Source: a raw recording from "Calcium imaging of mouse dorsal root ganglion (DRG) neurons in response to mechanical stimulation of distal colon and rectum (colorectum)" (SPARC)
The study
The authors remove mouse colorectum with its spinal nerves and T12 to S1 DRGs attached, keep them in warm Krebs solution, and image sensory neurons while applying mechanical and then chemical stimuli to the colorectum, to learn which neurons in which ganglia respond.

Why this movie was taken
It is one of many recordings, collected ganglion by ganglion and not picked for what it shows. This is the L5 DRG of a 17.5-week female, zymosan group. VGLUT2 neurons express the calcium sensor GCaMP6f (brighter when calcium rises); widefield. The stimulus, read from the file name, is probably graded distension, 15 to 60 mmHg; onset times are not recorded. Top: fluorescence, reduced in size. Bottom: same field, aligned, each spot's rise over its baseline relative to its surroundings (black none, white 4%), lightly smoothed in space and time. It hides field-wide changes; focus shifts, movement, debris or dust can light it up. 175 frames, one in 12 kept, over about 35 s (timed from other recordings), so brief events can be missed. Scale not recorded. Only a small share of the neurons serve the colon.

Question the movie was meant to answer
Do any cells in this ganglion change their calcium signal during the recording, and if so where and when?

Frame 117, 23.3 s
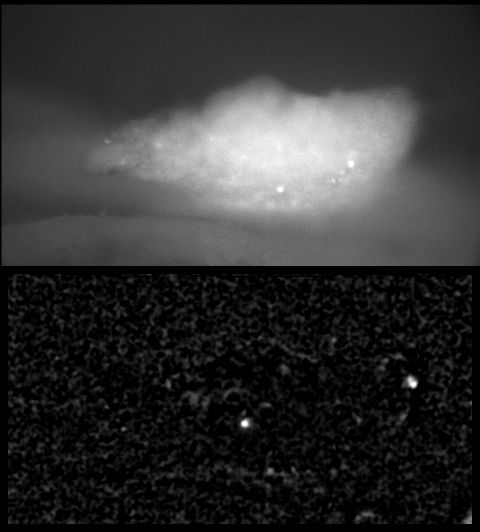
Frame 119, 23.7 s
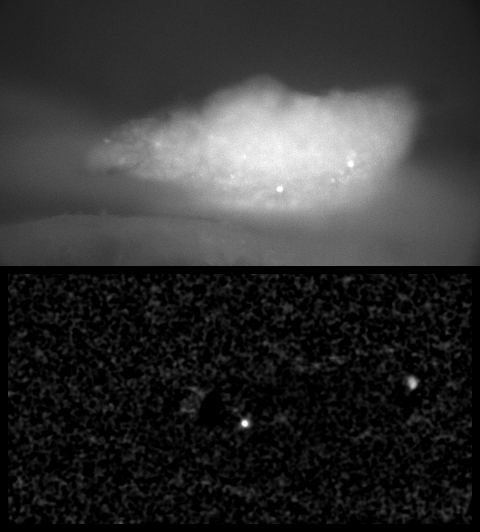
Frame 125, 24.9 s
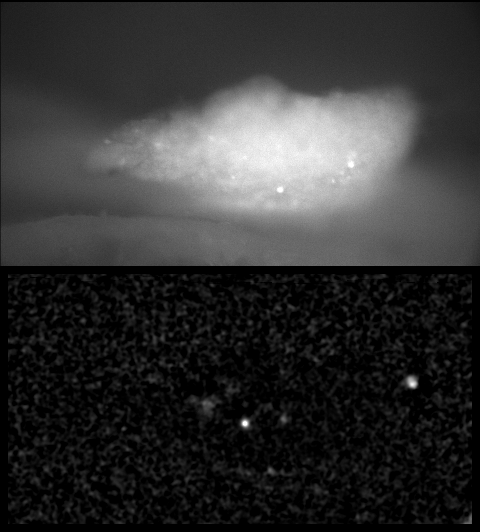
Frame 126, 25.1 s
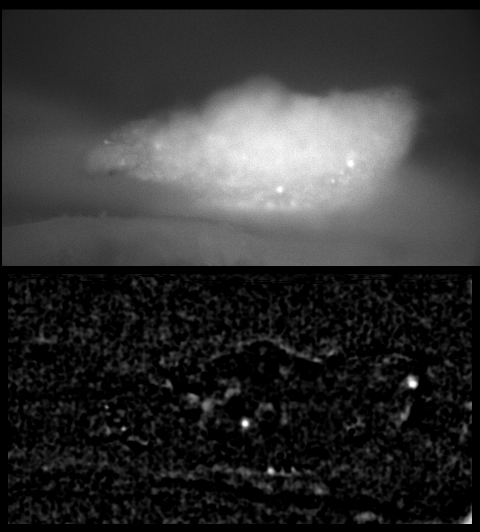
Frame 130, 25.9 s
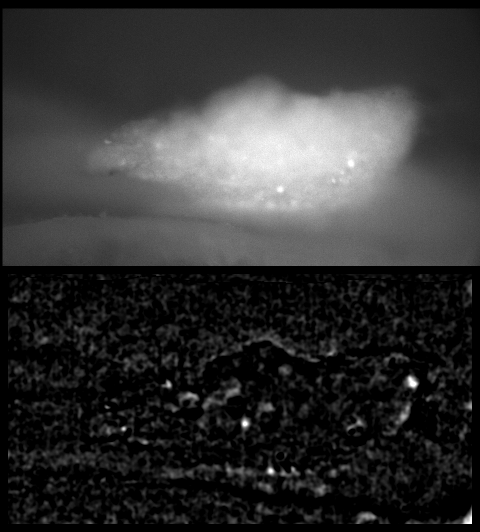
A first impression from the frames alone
A neuron switches on late and stays at a calcium plateau through a release and a further displacement. Seen: a fixed round spot rises over about 1 s from about 22.3 s, while the preparation is held still in its third displaced position. It reaches about 6% above its surroundings, stays bright through the pause at about 23.7 to 24.9 s and gains nothing visible at the fourth and largest displacement. It dims slowly from about 27 s and is nearly gone by 35 s. Keeping its place and brightness across opposite shifts argues strongly against movement. Established: GCaMP6f in these somata usually fades within one to two seconds once spiking stops, so the plateau implies continuing calcium entry. Inference: this looks more like a self-sustained discharge that outlasts its trigger, or spontaneous firing, than pressure coding. Afterdischarge in a sensitised zymosan afferent is attractive, but neither a colonic origin nor any effect of zymosan is shown. The map saturates near 4%, so modulation at the steps could be hidden there.

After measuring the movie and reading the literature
Neuron stays active through a pressure release
One sensory neuron in a mouse ganglion switched on late in the third of four probable gut-distension steps, stayed bright through the following 1.5-second release, and faded about twice as slowly as other cells there; whether distension started it, whether it serves the gut and whether inflammation matters are all untested.

First, what could not be tested: no pressure trace, no second distension run at this plane, no full-rate data and no proof of colonic origin. The count is one neuron and one event.

The event itself is real. A compact, round spot in the bulk of the L5 ganglion is flat for 22 s, rises from 22.5 s to 90% of peak by 23.1 s, reaches 6-7% over its surroundings, and is still a little raised at 35 s. Comparing undisplaced pauses only, it changed by 5.3%, the next strongest spot by 2.4%, with a pixel SD of 0.34%. Its centre hardly moves. The plateau appears in the fluorescence panel, so smoothing and clipping of the lower panel did not make it; frame skipping could hide a train of transients inside it.

The stimulus clock can largely be recovered. The black border left by alignment steps four times, each for about 5 s, with matching timing in the Lyr1 movie, as expected from the laboratory's 15, 30, 45 and 60 mmHg series at two focal planes. On this clock the neuron ignored two steps, began about 4 s into the third and did not fade in the 1.5-s release: 6.5% against 6.3% before. It gained nothing in the fourth.

A cell at the ganglion edge fell from 6.2 to 3.6% in the same pause and recovered, so a release can show within this time, although that cell sits near a moving outline. Five events in four other cells of this ganglion decay with time constants of 1.5-2.0 s; this soma's tail is 3.8 s. Continued firing or calcium entry is the best reading, with slow clearance or indicator saturation not excluded.

What started it is open. Two of three focal events here begin in step three, but the third begins in the pause, and the steps fill about half the recording, so coincidence is easy. Distension-triggered discharge and spontaneous discharge are about equally likely. Decline steepens after the last release in the ring-corrected trace but not in the Gaussian fit, so a role for pressure there is unproven. The soma was silent in the shear movie at its own plane. The laboratory's earlier survey found 0.9% of colorectal afferents in L5, all high-threshold; colonic origin is possible, not shown.

Zymosan is not implicated. In one of two saline movies a soma also stayed bright in the pause and after the last step, though it was already active at the start.

Spontaneous and persistent sensory activity is known. The source paper sorts neurons by threshold; its text, as searched, does not treat discharge that outlasts a step, and its plotted traces could not be seen. This adds one unrepeated example.

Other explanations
1. Movement, focus or dust, 3%: opposed by the fixed centroid and a high level in the undisplaced gap. Dark rings nearby are displaced dust shadows and stay separate.
2. Spontaneous or non-colonic discharge, 40%: 4 other cells of this ganglion light up in the shear movies, for 4-8 s each, though shear is itself a stimulus. This soma was silent in 35 s at its own plane in the shear movie and for the first 22 s here, which neither run is long enough to make decisive.
3. High-threshold pressure response with slow calcium clearance, 17%: supported by onset in step 3, slow tail and a steeper fall after step 4; opposed by no fall in the gap, no gain in step 4, and silence at the probable 30 mmHg step. Saturation of the indicator could hide a gain and could delay the visible fall (a check quotes GCaMP6 saturating near 0.5 Hz in DRG in vivo), so this is not excluded.
4. Zymosan sensitisation: no evidence. A saline S1 soma was also bright in gap 3 (16.8%, against -0.3% in gap 2) and after step 4 (25%, then 18% at 35 s; tau 26 s). It was already active at time 0 (13%), so it is not a clean match and may be spontaneous.
5. Two stacked cells summed by widefield imaging: opposed by the stable centroid, not excluded.

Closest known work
Nearest opened: PMC11017743 (opened at passages): spontaneous activity in DRG neurons by GCaMP6s in inflammatory pain models, shown peripheral with lidocaine. Same kind of signal; different organ, indicator and test. What is left as new is only one example, in an intact colorectum-DRG preparation, held through a probable pressure release.
- PMC7991386, opened: same preparation and steps; classifies by threshold, not by persistence after release.
- PMC6513768, opened at passages: 791 colorectal afferents, 0.9% in L5, all seven high-threshold. Passages returned report no outlasting discharge.
- PMC3791392, opened at passages: maintained discharge in mouse rectal afferent endings during maintained stretch; stretch not released.
- PMC4220011, opened at passages: NaV1.9 and responses of colonic afferents to sustained distension; nerve recordings, mechanism lead only.
- PMC6288476, opened at passages: review of afferent classes; zymosan reduces the share of silent afferents.
- PMC4565551 and PMC11452489: abstracts in search results only.

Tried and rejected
- Frame correlation gave shifts under 0.5 px because the stack was already aligned; the black border was used instead.
- Treating Lyr1_2d as a repeat: rejected, its border trace matches the main movie.
- Automatic spot detection in other movies gave mostly step-locked displacement artefacts. Comparing undisplaced gaps (gap 3 minus gap 2) was cleaner: this soma 5.3%, next highest 2.4%, pixel SD 0.34%.
- The bend at the last release as proof of pressure dependence: rejected, since Gaussian amplitude does not fall there and log fits give tau 21 s before and 3.7 s after with dust shadows in the way.
- Step-locked onset as proof of a trigger: rejected, steps cover about 55% of the time.
- Literature searches for afterdischarge in colonic afferents returned no direct match.
- Processing: 1 in 12 frames kept (0.2 s apart), so single transients are invisible and the plateau could be a train of them. Downsizing and widefield blur lower the amplitude. The bottom panel's clipping at 4% and smoothing shape its flat top, but the plateau is present in the unsmoothed top panel.

